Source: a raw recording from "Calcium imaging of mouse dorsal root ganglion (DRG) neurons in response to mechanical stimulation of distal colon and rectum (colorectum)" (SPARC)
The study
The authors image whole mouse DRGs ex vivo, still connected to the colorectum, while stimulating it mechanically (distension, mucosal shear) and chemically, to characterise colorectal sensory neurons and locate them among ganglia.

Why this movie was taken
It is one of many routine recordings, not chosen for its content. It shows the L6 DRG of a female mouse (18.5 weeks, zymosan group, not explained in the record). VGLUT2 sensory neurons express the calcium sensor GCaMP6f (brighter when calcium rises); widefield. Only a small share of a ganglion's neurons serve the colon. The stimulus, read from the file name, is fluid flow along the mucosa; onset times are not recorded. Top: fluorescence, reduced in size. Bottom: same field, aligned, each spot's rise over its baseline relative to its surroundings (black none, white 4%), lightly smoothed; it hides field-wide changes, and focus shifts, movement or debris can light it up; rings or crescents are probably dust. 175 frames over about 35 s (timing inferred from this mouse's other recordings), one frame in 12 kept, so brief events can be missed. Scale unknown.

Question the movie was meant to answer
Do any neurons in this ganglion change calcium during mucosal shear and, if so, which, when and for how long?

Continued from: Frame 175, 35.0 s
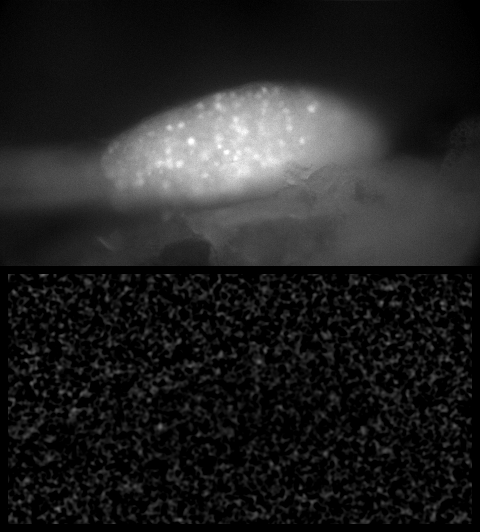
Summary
Sensory neurons in the L6 ganglion send axons to peripheral targets, including, for a minority, the colorectum. Known from other work, shear can open mechanically gated channels in mucosal endings. Spikes then invade the soma, calcium enters, and GCaMP6f brightens and fades over about a second. Here most neurons stayed at rest. Possible weak signals, about 1–2%, came mostly one after another:
- a soma of the early edge pair, 0–1.4 and 2.2–4.2 s, with short weak returns near 14.3–15.1, 20.3 and 23.5 s
- a trunk-end patch, 0.2–1.4 s
- a soma beside the connective tissue, 3.6–7.0 s, strongest at 5.8 s
- a neuron toward the trunk end, 7.4–13.3 s, strongest at 8.9 s
- a broad patch at the connective-tissue border, intermittently 10.5–17 s, perhaps a deep neuron
- a free-edge site, a slow rise from about 19.7 s and a level near 1% from 23.3 s onward
- a trunk-end soma, from 33.4 s, peaking at 34.2 s and still raised at 35.0 s

The last soma lies several soma widths nearer the trunk than the 7.4–13.3 s neuron, so these are different cells. The ganglion kept its focus and moved by only a few percent of a soma's width, so movement is a poor explanation for most of these spots; the line along the free margin after 28 s is the exception. From about 18.9 to 19.5 s, and nearly so until 23 s, the ganglion was quiet.

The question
The movie answers this only partly. It shows no strong or coordinated calcium response in the resolved neurons. None of these signals rises by 3% within 0.2 s, the mark used for a transient in earlier work of this kind (PMC6513768), whereas in a distension recording of this ganglion at another focal plane one soma rose by about 10% with steps that large. The best candidates are the trunk-end neuron at 7.4–13.3 s and the separate soma at 33.4–35.0 s. The latter's position also brightened by about 2%, twice, during the distension recording of the same plane, which suggests a real cell that may serve the colorectum. The mucosal shear recording at the other plane showed no clear transient. Whether shear drove any of these signals cannot be judged without a flow onset, and brief spikes or deep neurons could be missed. Spontaneous firing remains possible.

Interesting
1. The trunk-end neuron held calcium up for seconds, with rises near 8, 11 and 12.7 s, rather than jumping and fading. This could mean low-rate, repeated firing, spontaneous or from a slowly adapting ending, or slow calcium clearance. Confidence is low to moderate. Repeated timed flow, with recording from its axon or blocking spikes with lidocaine, as done for spontaneous firing in other DRGs (PMC11017743), would test this.

2. The brightest somata mostly stayed steady, but one bright edge soma fluctuated more than any other resolved cell, about twice as much as an equally bright neighbour, and it also fluctuated in the distension recording. It may be spontaneously active. I am fairly sure that it differs from its neighbours, less sure why. A long recording without stimulation, before and after lidocaine on the nerve, would show whether spikes drive it.

3. Few VGLUT2 somata are resolved at the end opposite the trunk. In the other focal plane of this ganglion more spots that look like somata are resolved there, and a neuron close to that end responded strongly to distension, so focus explains at least part of the gap. How many neurons it holds is a guess. Clearing the ganglion and staining for neurons and axons would tell.

